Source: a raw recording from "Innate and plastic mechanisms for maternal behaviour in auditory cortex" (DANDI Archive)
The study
The authors imaged excitatory or inhibitory neurons of the auditory cortex in female mice while playing pure tones, recorded pup distress calls, and calls morphed to be faster or slower. They ask how much of the cortex's sensitivity to pup calls is innate, and how experience with pups and oxytocin shape it.

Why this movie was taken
It is one of many recordings. Mouse NV21 (C57BL/6), a virgin female co-housed with a mother and litter, was tested for pup retrieval every 12 hours and imaged at baseline, at first retrieval and 24 h later; this is the 24 h session, with pure tones. Sound times are not stored, so no brightness change can be tied to a tone. One grey panel: in vivo two-photon imaging of a calcium indicator (type not recorded) in excitatory neurons; a cell brightens as calcium rises with firing. Frames are about 0.26 s apart for 59 s, an excerpt (raw frames 69-302 of 1450). Each is a running mean of 3 frames (0.8 s), lightly smoothed, so fast events are blurred. Contrast is fixed (gamma 0.7). Motion and bleaching are not corrected. Scale and orientation are not recorded.

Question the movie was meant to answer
Which excitatory neurons, if any, change in calcium signal during a session of pure tones at this stage of co-housing, and when?

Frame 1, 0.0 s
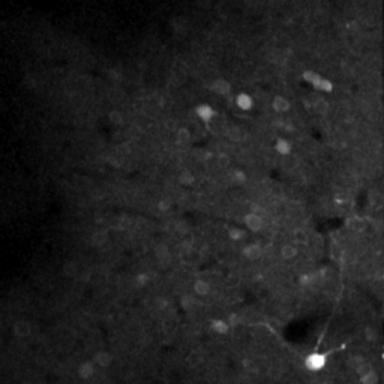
This is a population of excitatory neurons in auditory cortex, each reporting its firing through a calcium indicator. When a neuron spikes, voltage-gated channels admit calcium, which binds the indicator and brightens the soma, then is pumped out over roughly a second. In auditory cortex generally, pure tones drive sparse subsets of these cells according to frequency tuning, shaped by local inhibition and by experience. Here the virgin female is 24 h past her first pup retrieval, so the recording asks which cells are active during tones at this stage.

At this moment most neurons sit near a low baseline: many somata are faint rings, because the indicator fills the cytoplasm but stays out of the nucleus, against a dim haze of neuropil. A few somata are bright and filled, and one, beside a large dark vessel, is bright enough to reveal several of its processes. One frame cannot separate high calcium from heavy indicator expression; filled nuclei are known to accompany overexpression or poor health, so these cells may be steadily bright rather than firing. The smaller dark gaps are probably vessels too, where no labelled cells lie. The dark flank likely reflects poorer labelling or optical access, so silence there would mean little.

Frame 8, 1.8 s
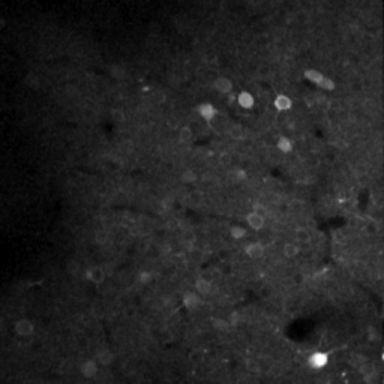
One excitatory neuron, in the cluster of bright filled cells, is probably firing. It begins as a faint ring, brightens from the first half second and has at least tripled by 1.8 s, with thin processes now visible. Calcium is likely accumulating over a burst of spikes faster than it can be pumped out; its nucleus stays dark, as expected for a cytoplasmic indicator. The nearest filled somata change by less than a fifth, so the rise is cell-specific, but two seconds is too short to tell whether those cells are firing steadily or merely heavily labelled.

The brain also slides slightly sideways between about 0.3 and 1.3 s, so some change of depth is possible. The brightest neuron's long processes, a soma left of the large vessel and one body of an elongated pair dim smoothly from the first frame, while another soma and a short dendrite brighten. Such smooth fading would also fit calcium being cleared after activity that preceded the clip, so these changes stay ambiguous. Whether a tone drove the ring cell is unknown.

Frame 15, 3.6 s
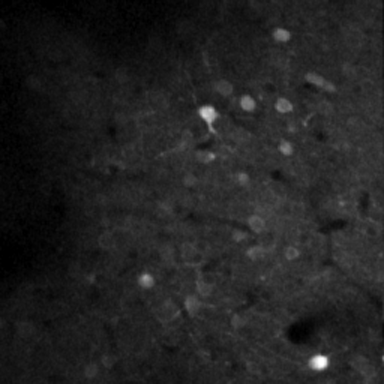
Several excitatory neurons probably fire in quick succession. The ring cell in the upper cluster peaks at 2.0 s and then dims to about half as calcium is cleared. A small ring-shaped neuron above the large vessel begins at 2.0 s, triples by 2.8 s and is already fading at 3.6 s. The neuron with the thick process doubles between 2.6 and 3.1 s, when its fine dendrites light up with the soma, as expected if spikes spread back into them and open calcium channels there too. A soma near the dark upper edge rises over the same second and peaks at 3.3 s, and a lower-left soma is still brightening at 3.6 s.

The brain really does move here: it slides further sideways, several faint rings blur, and the steady filled soma below the cluster loses about a quarter of its brightness by 3.1 s. The cells that brighten do so against this general loss, which favours calcium, but dendrites and somata may also have been helped into focus. The lower-left soma is the least certain of them.

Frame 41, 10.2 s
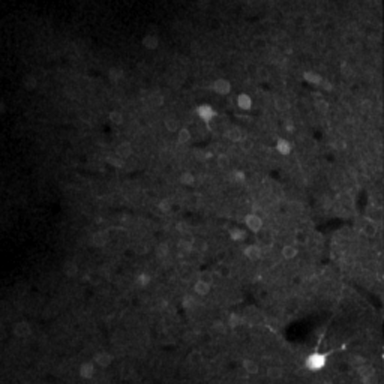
The brightest neuron, beside the large vessel, becomes active at the end of this interval. Its soma had been dimming slowly since the start; from about 9.5 s it climbs by more than half, and its dendrites light up with it by 10.2 s, while the filled soma below the cluster and the larger ring neuron hold steady. Calcium rising through one whole cell fits a strong burst.

Before that, calcium is mostly being cleared. The lower-left soma peaks at 4.1 s and fades with a time constant near one second, as does the soma near the upper edge; those curves fit an indicator unloading, although the brain was still settling sideways. The ring neuron in the upper cluster dims by 4.6 s, brightens again by 5.9 s, stays bright to about 7 s and falls to a faint outline by 9.2 s, probably a second burst. Its round filled neighbour rises by about two thirds at 6.1 s, one body of the elongated pair brightens by 7.5 s and a ring cell toward the dark flank flares at 7.4 s. The thick-process neuron rebounds near 5 s and then dims. Several neighbours thus fire within two seconds, though residual movement may contribute.

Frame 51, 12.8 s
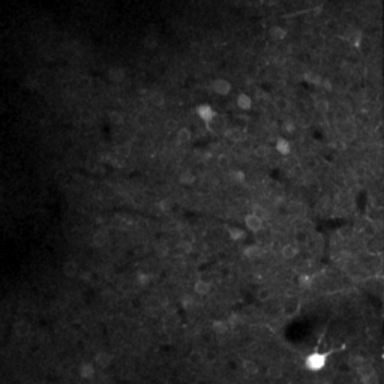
The brightest neuron is firing strongly. Its soma has roughly doubled since 9.2 s, reaching a plateau by 10.8 s, and its dendrites beside and across the large vessel are brightest at 10.8 to 11.0 s and then fade over two seconds. Spikes travelling back into the dendrites would admit calcium there; thin dendrites are known to clear calcium faster than a large soma, which would fit the soma staying bright longer. The filled soma below the cluster, the larger ring neuron and the vessel outlines do not change, so the plane has not visibly moved. The soma saturates the display, so its true rise is larger, and heavy labelling does not prevent this cell from responding.

Between 12.3 and 12.8 s activity spreads to much of the field. A small bright body and long dendrites above the vessel brighten, as do cells near the upper edge, and the neuropil gains more than a tenth. The neuropil signal is known to pool the activity of many axons and dendrites (PMC5519560), so this is probably a surge of shared input and firing. The round filled neuron and the elongated pair dim gradually, consistent with calcium clearance.

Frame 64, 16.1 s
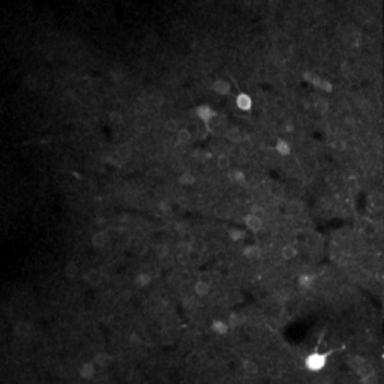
One excitatory neuron in the upper cluster, round and filled, fires a burst of several spikes. It sits at a low, even level until 14.6 s, then brightens more than fourfold to a peak at 15.6 to 15.9 s, with a thin process visible. The cytoplasm outshines the nucleus, as expected when calcium enters through the membrane and binds an indicator largely kept out of the nucleus. The filled soma below it stays steady, so the rise is specific to this neuron. At least one filled cell can therefore still respond.

The burst is set within wider activity. The field-wide surge peaks at 13.1 s, when the neuropil stands almost a fifth above its earlier level, and subsides within about a second; the soma near the upper edge fades with it, while the small body above the vessel stays raised longer. A second, smaller rise follows at about 15 s: the soma left of the large vessel reaches a peak, dendrites above the vessel and scattered neurites light up, and one body of the elongated pair brightens. Few structures dim as these brighten, and vessels and larger rings keep their outlines, so firing explains them better than movement.

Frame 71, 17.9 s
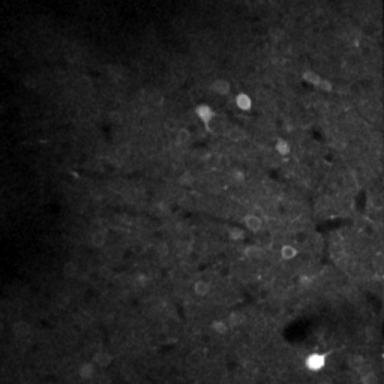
A small ring-shaped neuron above the large vessel begins a burst at the end of this interval, in the same place as the cell that flared between 2.3 and 2.8 s. Its cytoplasm stays faint until 17.4 s, then brightens at 17.7 s and has about tripled by 17.9 s while its nucleus stays dark, fitting calcium entry through the membrane. The larger ring neuron nearby does not brighten with it, so the change is cell-specific.

The neuropil rises at the same moment, by more than a tenth between 17.4 and 17.9 s, and fragments of neurites appear beside the vessels. Few structures dim, and the vessels and the steady filled soma are unchanged, so the small ring cell is probably one member of a broader surge of activity rather than a cell brought into focus.

The round filled neuron meanwhile dims from its peak as calcium is cleared, its rim fading toward an even fill and its thin process disappearing. The thick-process neuron brightens by about three quarters up to 17.4 s while its neighbours hold steady, which suggests firing there too. The brightest neuron's processes fade, probably as their calcium falls.

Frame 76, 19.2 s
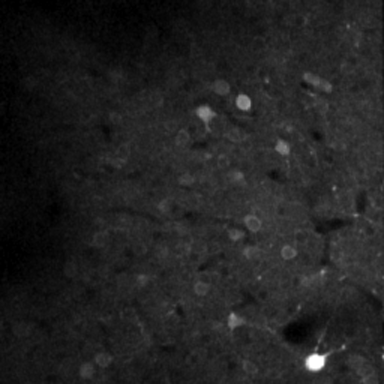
The small ring-shaped neuron above the large vessel has finished its burst and is clearing calcium. Its cytoplasm peaks at 18.2 s, at nearly four times its resting level, and falls with a time constant of about 0.8 s to a modest ring by 19.2 s. The larger ring neuron nearby holds steady, so this is not a general loss of signal. Such a decay fits pumping out of calcium plus unbinding from the indicator, though the 0.8 s averaging blurs the true rate. The neuropil peaks with it at 18.2 s and subsides over the next second.

A triangular neuron left of the large vessel then fires. It rises about fourfold from 18.2 to 18.9 s, its long process brightens with the soma, and it is already dimming by 19.2 s. The soma beside it fades over the same time, but it had been fading since 15.1 s, so this is a slower decay that overlaps the new rise and need not mean an exchange of depths. The brightest neuron's processes return from 18.9 s, probably with renewed firing.

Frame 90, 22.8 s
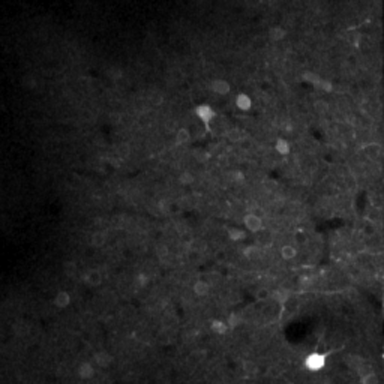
Individual neurons fire in turn across these seconds. In the upper cluster the round filled neuron brightens again, by about a third, to a peak at 20.5 s, and the thick-process neuron and one body of the elongated pair rise with it at 20.0 to 20.5 s. Each then dims, as expected when firing stops and calcium is pumped out, while the filled soma below them stays level.

Left of the large vessel, the triangular neuron fades smoothly to near baseline by 21.0 s. The soma beside it has by then fallen to almost nothing; it rises sharply between 21.0 and 21.8 s and begins to decay. The two cells therefore have separate time courses. The brightest neuron's dendrites are clearest at 19.5 to 20.0 s and then shorten, probably as dendritic calcium falls.

The small ring neuron above the vessel dims to a weak rim. A branched process above the vessel lights up at 21.5 s, weakens and returns at 22.8 s. By then a lower-left ring cell, other neurites and the thick-process neuron are brightening together while few structures dim, so a new surge of activity is starting.

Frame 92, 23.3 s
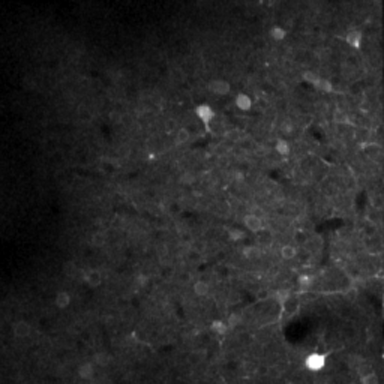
A field-wide surge of activity sweeps the auditory cortex, the largest so far. The neuropil brightens by about a third from 22.3 to 23.3 s, and dendrites branching above the large vessel, fine neurites, two somata near the upper edge, the thick-process neuron and a lower-left ring cell light up with it. Neuropil signal is known to pool calcium in many axons and dendrites (PMC5519560), so many cells and inputs are probably active within the same second.

Movement is a poor explanation. About two thirds of the field brightens while almost nothing dims, and the vessels, the steady filled soma and the larger ring neuron keep their outlines. A brighter laser would have lifted the filled somata in proportion, which did not happen. The upper-edge cells and the small body above the vessel also brightened together near 13 s, so they may be recruited repeatedly.

A bright point grows on a thin process left of the upper cluster; it is probably a bouton, spine or steep neurite taking part. A tone, a movement of the animal or a spontaneous wave could have started the surge; without sound times none can be chosen. Epileptiform events in some GCaMP6 lines also appear as neuropil-wide flashes (PMC5604087), but this mouse's indicator is not recorded.

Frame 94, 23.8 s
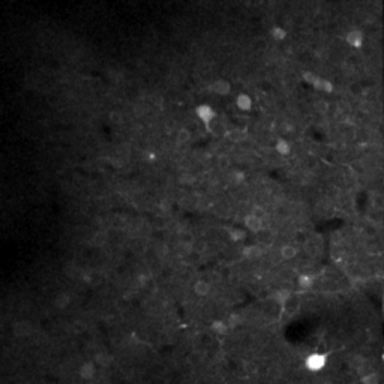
The surge is now subsiding. The neuropil falls by about a tenth from its 23.3 s peak, and the dendrites branching above the large vessel, the fine neurites and the lower-left ring cells fade together, mostly between 23.6 and 23.8 s. This fits firing that has ended and calcium being pumped out across many axons and dendrites at once; the vessels and the steady filled soma keep their shape, so the plane has not visibly moved. The dark vessels stand out better simply because the tissue around them carries less haze.

The cells unload at different rates. The neuron with the bright corner near the upper edge peaks at 23.6 s and has only begun to dim, having lost its fine processes first, as expected if thin neurites clear calcium faster than a soma. The small body above the vessel stays raised. The bright point left of the upper cluster also peaks at 23.6 s and then dims, while its thin process disappears; a bouton or spine with its own calcium would do this. A bright fragment emerging at lower left is probably another active neurite. One body of the elongated pair is slowly brightening.

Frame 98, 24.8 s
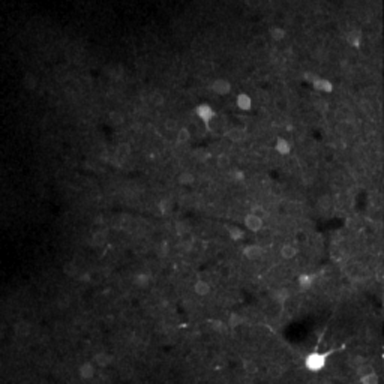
Most neurons recruited by the surge are clearing calcium, while the brightest neuron is probably firing again. Its dendrites beside the large vessel brighten about threefold from 23.8 s, a fine neurite, possibly its own, appears across the vessel, and its saturated soma rises slightly. The steady filled soma and the vessels do not change, so calcium spreading through this one cell explains the arbor better than drift.

The two somata near the upper edge and the dendrites above the vessel fade over one to two seconds, about the time a GCaMP indicator is known to take to unload (half-decay near 0.5 to 2 s in PMC4177405, though the indicator here is unrecorded). The small body above the vessel stays bright, so it may still be firing. In the elongated pair, one body brightens as the other dims; they are probably two neurons active at different times. The larger ring neuron hardly changes. The bright point left of the upper cluster drops to less than half, again fitting calcium being cleared from a small neurite or bouton.

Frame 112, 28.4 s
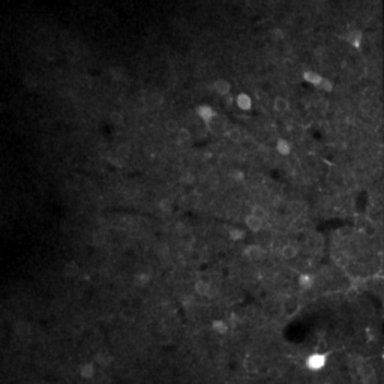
Several neurons become active one after another, and a new surge begins at the end. One body of the elongated pair triples between 25.1 and 27.6 s while its partner dims to half, so the two are separate cells with their own firing. Left of the large vessel, a soma rises sharply from 26.6 s to about 27.4 s and then holds, probably a burst. Meanwhile the brightest neuron's dendrites and the small body above the vessel dim gradually, consistent with calcium clearance.

By 28.4 s the small body, the bright-cornered neuron near the upper edge and branching processes along the vessel have lit up again, and the neuropil on that side of the field has risen a little. Few structures dim, and the steady filled soma does not change, so this is more likely the same group of cells and inputs being recruited than a return to an earlier depth. The surges near 13, 18 and 23 s and this one are each separated by about 5 s, which hints at a repeated drive or a slow rhythm; sound times are needed to tell. The round filled neuron brightens by about a quarter, possibly weak calcium entry.

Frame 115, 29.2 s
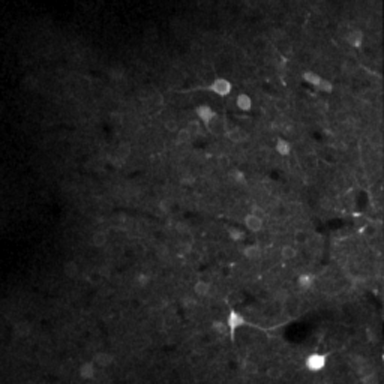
Two excitatory neurons fire as the latest surge fades. One lies in the upper cluster beside the round filled cell: its soma is a dim, even disc through 28.4 s, then brightens about fourfold by 29.2 s, with the cytoplasm outshining the nucleus and a long process visible. The other is the triangular neuron left of the large vessel, which rises about tenfold from 28.4 s with its dendrites and long process. Calcium entering soma and processes together fits strong bursts with spikes spreading into the arbor.

The round filled neighbour, the soma beside the triangular cell, the branching processes above the vessel and the neuropil all dim meanwhile. They had been bright at 28.4 s, so these falls are probably calcium clearance rather than a change of depth; the steady filled soma and the vessels do not change. Bright neurites near the T-shaped vessel light up too, perhaps axons or dendrites of other active cells. The upper-cluster neuron is a different cell from the round filled one that fired at 16 s, so two neighbours there have now responded separately.

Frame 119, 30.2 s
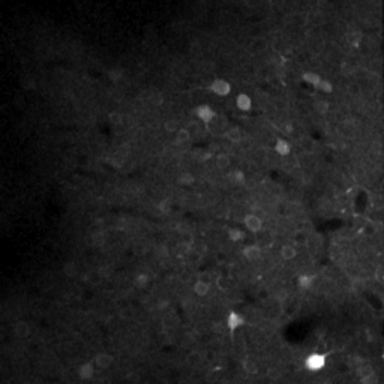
The two neurons that fired at 29 s are clearing their calcium. The upper-cluster neuron peaks at about 29.4 s and falls with a time constant near 0.7 s: its bright rim gives way to an even fill by 30.0 s and its long process fades. The triangular neuron left of the large vessel falls about half as fast, and its long process shrinks to a faint stub by 30.2 s while the soma is still bright, as expected if thin processes clear calcium sooner than the cell body. Both decays are smooth, and each has its own rate, which a single movement of the tissue would not produce.

The round filled neighbour, the steady filled soma and the larger ring neuron hold nearly level, so this is not a general loss of signal. The bright neurites near the T-shaped vessel fade over the same second. A thin crescent above the triangular neuron, probably the edge of a soma or a neurite, appears by 30.0 s; it is too faint to interpret.

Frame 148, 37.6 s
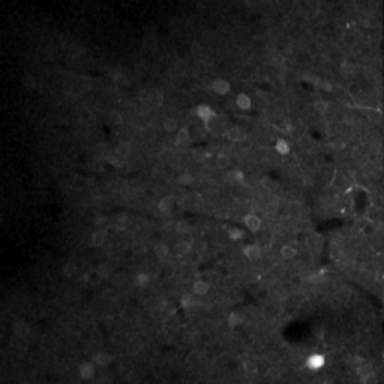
These are the quietest seconds so far: calcium is mostly being cleared, with one clear burst. Left of the large vessel, the soma beside the triangular neuron is near baseline at 30.5 s, rises sharply to a peak at 31.7 s and decays over about two seconds, with a smaller rise at 35.1 s. The triangular neuron is still fading from its own burst, so both are visible together for a time; their signals follow separate firing rather than an exchange of depth.

The other active cells run down slowly. The small body above the vessel dims by about 33 s, and the round filled neuron, the elongated pair, the thick-process neuron and the brightest neuron all decline gradually. Falling calcium probably explains this, because the steady filled soma and the larger ring neurons do not change, which also argues against general bleaching or loss of focus.

From about 36.4 s neurites light up beside a small vessel toward the edge of the field, and a soma above the triangular neuron brightens. These are probably a few local inputs or cells becoming active.

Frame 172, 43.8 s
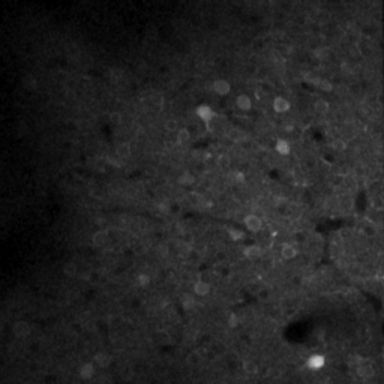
One excitatory neuron right of the upper cluster gives a textbook calcium transient. Its soma is barely detectable through 39.7 s, then reaches a peak at 40.7 s with a bright cytoplasm, a dark nucleus and a thin process, as expected after a burst admits calcium. It falls smoothly with a time constant of about 2.4 s to a faint disc at 42.8 s, and brightens again by 43.8 s to about half the first peak, probably with a second, weaker burst. The filled soma below it stays steady. It is in the same place as the ring neuron that fired at 2 and 6 s, so the cell seems to respond repeatedly.

Other neurons join in. The larger ring neuron, level until now, brightens by about 40% near 40.4 s and returns. The thick-process neuron nearly doubles by 42.0 s, its process brightening with it, and a bright point left of centre flares at the same time and decays over one to two seconds, probably a bouton, spine or active neurite. The neuropil rises slightly at 38.7 s and more clearly by 43.8 s. The round filled neuron dims, most likely as calcium keeps falling.

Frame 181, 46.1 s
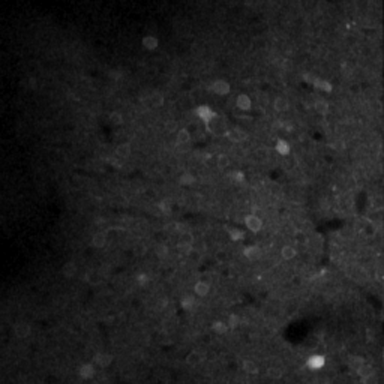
The neuron right of the upper cluster has stopped its second burst and is clearing calcium. It fades smoothly from 43.8 s, with a time constant of about 2.5 s, close to that after its first burst, and ends as a faint ring by 46.1 s. A soma outline around a dark nucleus remains and the filled soma below it holds steady, so the cell has not left the plane. This supports repeated activity.

A modest field-wide rise accompanies the start. The neuropil peaks near 44.2 s, almost a fifth above its level at 43.0 s, and subsides by about 45.8 s. Within it the soma left of the large vessel rises sharply from 44.0 to 44.8 s and has lost about half by 45.8 s, while scattered neurites and a point near the T-shaped vessel light up and the point beside the larger ring neuron fades. A ring cell near the dark upper edge rises from 44.3 s to a peak at 45.3 s. Cells that brighten at slightly different moments and decay at their own rates fit firing better than movement, and vessels and larger rings keep their outlines. The elongated pair's gradual brightening remains ambiguous.

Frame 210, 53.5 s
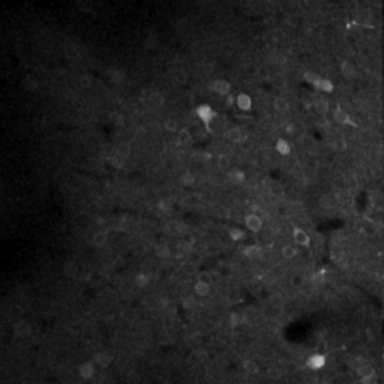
Two excitatory neurons in the upper cluster fire in succession. The thick-process neuron brightens from 48.4 s and has about tripled by 49.2 to 49.4 s, when fine dendrites light up on every side of its soma, then fades over several seconds. Spikes propagating back into the dendrites would admit calcium there as well as in the soma. Refocusing is unlikely: the dendrites light up around one cell only, while the steady filled soma, the rings and the vessels do not change. A soma near the upper edge flares at the same moment, and the small ring neuron above the large vessel rises slightly.

The round filled neuron beside it rises only afterwards, about threefold from 49.7 to 50.7 s, with a bright rim that softens to an even fill by 53.5 s, again fitting calcium entry and clearance. The delay does not show that one drives the other.

By 53.5 s another ring neuron left of the T-shaped vessel has brightened over more than a second. It lies next to the small ring cell that flared near 18 s but is a different neuron. One body of the elongated pair and a cell with processes toward the upper right also brighten, so a few more cells are probably becoming active.

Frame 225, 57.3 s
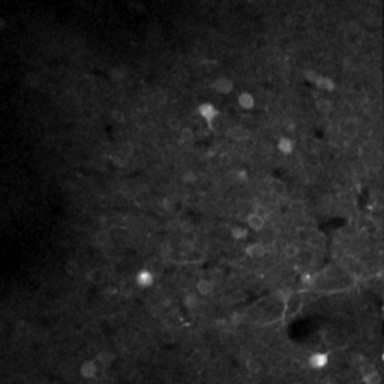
One lower-left excitatory neuron may begin to fire strongly, but it does so as the brain moves. Its soma is a blur until 54.8 s and a dim, round disc at 55.3 s, then rises about fivefold and is one of the brightest cells by 56.1 s. It stays bright to 57.3 s, so firing may continue or clearance may be slow. It brightens while the usually steady filled soma loses about a third and other cells blur, which favours calcium. It lies where a soma brightened near 4 s, however, and thin curved neurites seen beside it then are back now; the tissue was displaced on both occasions, so a heavily labelled cell brought into focus remains possible.

Before this movement, the brightest neuron rises by more than half from 53.2 to 54.3 s, probably a new burst, since its neighbours are steady. The ring neuron left of the T-shaped vessel fades after 53.5 s over one to two seconds, fitting calcium clearance. The thick-process and round filled neurons dim near 55.6 s, at least partly from blur. By 57.3 s the branching dendrites above the large vessel light up again and the neuropil rises, perhaps another surge, though movement continues.

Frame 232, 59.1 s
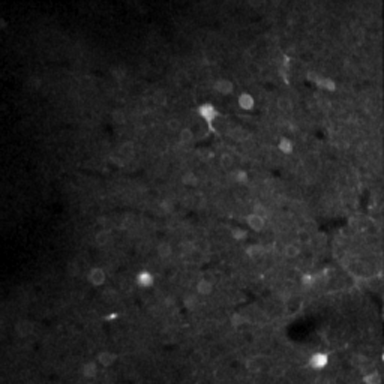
A lower-left ring neuron probably fires a brief burst, but the brain is moving as it does. Barely detectable at 57.6 s, its cytoplasm brightens about fivefold to a peak at 58.4 s around a dark nucleus, then dims to a modest ring by 59.1 s. Calcium entry and clearance would fit. The steady filled soma loses about a quarter of its brightness over the same moments, however, and the branching dendrites above the large vessel fade as a cell with processes toward the upper right emerges, so refocusing cannot be excluded. A bright fragment below the ring, probably a neurite, appears with it.

The thick-process neuron brightens by about a third between 57.3 and 58.4 s with its process and finer dendrites, as it did in its burst at 49 s, when the tissue was still; it is probably firing again.

The strongly bright soma beside the ring has stayed bright for about three seconds. Calcium from a single burst should have fallen noticeably, so sustained firing or heavy labelling in a shifted plane are the remaining explanations. The round filled neuron regains a bright rim by 59.1 s, but the larger ring neuron blurs and resharpens too, favouring focus.

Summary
Excitatory neurons in auditory cortex report firing through calcium: spikes open voltage-gated channels, calcium binds the indicator, and the cytoplasm brightens until calcium is cleared. Many neurons here produced such transients, rising within about a second and fading over one to several seconds. The ring neuron right of the upper cluster fired at 2.0, 5.9, 40.7 and 43.8 s; the small ring neuron above the large vessel at 2.8 and 18.2 s; the round filled neuron at 15.9, 20.5 and 50.7 s; its neighbour at 29.4 s; the triangular neuron at 18.9 and 29.4 s, and the soma beside it at 15.1, 21.8, 27.4, 31.7 and 44.8 s; the thick-process neuron at 3.1, 42.0 and 49.4 s, with its dendrites at 3.1 and 49.4 s. The brightest neuron rose with its dendrites near 10.5 s, stayed high for many seconds and rose again at 54 s. Neuropil and many neurites surged together near 13.1, 18.2, 23.3, 28.4 and 44.2 s, most strongly at 23.3 s. Real tissue movement was confined mainly to the first 6 s and the last 5 s; between them the vessels and one filled soma held steady.

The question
The movie answers which neurons changed and when, but not why. The best-supported changes are those between 6 and 54 s, because they rose in single cells or across the field while static structures stayed put, and decayed smoothly at rates fitting an indicator. The changes before 6 s are probable, strengthened where the same cell fired again in the still period. The lower-left soma at 4.1 and after 55 s and the lower-left ring at 58.4 s remain uncertain, because the brain was displaced at those times. Faint cells may have fired unseen. Without sound times, none of this shows tone responses, and one session cannot reveal an effect of co-housing.

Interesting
1. The surges near 13.1, 18.2, 23.3 and 28.4 s were about 5 s apart, and some of the same cells joined several of them. A regularly repeated sound could do this, as could a spontaneous rhythm or the animal's movement; epileptiform events in some GCaMP6 lines also flash across the neuropil (PMC5604087). Confidence that these are activity is high, but that they are periodic is low, since the spacing did not hold throughout. Tone times and a movement record would test it.

2. The thick-process neuron's dendrites lit up with its soma at 49.4 s in still tissue, and the round filled neuron rose about a second later. Back-propagating spikes could explain the dendrites; shared input or chance could explain the succession, since the round neuron also fired at 15.9 s without its neighbour. Confidence is high for the burst and low for any link. Patch recording from the pair would test it.

3. The brightest and round filled neurons were heavily labelled yet clearly responded. The round neuron faded over several seconds and the brightest one declined over tens of seconds. Strong calcium buffering by the indicator or continued firing could each slow the fall. Confidence is moderate; simultaneous spike recording would separate them.

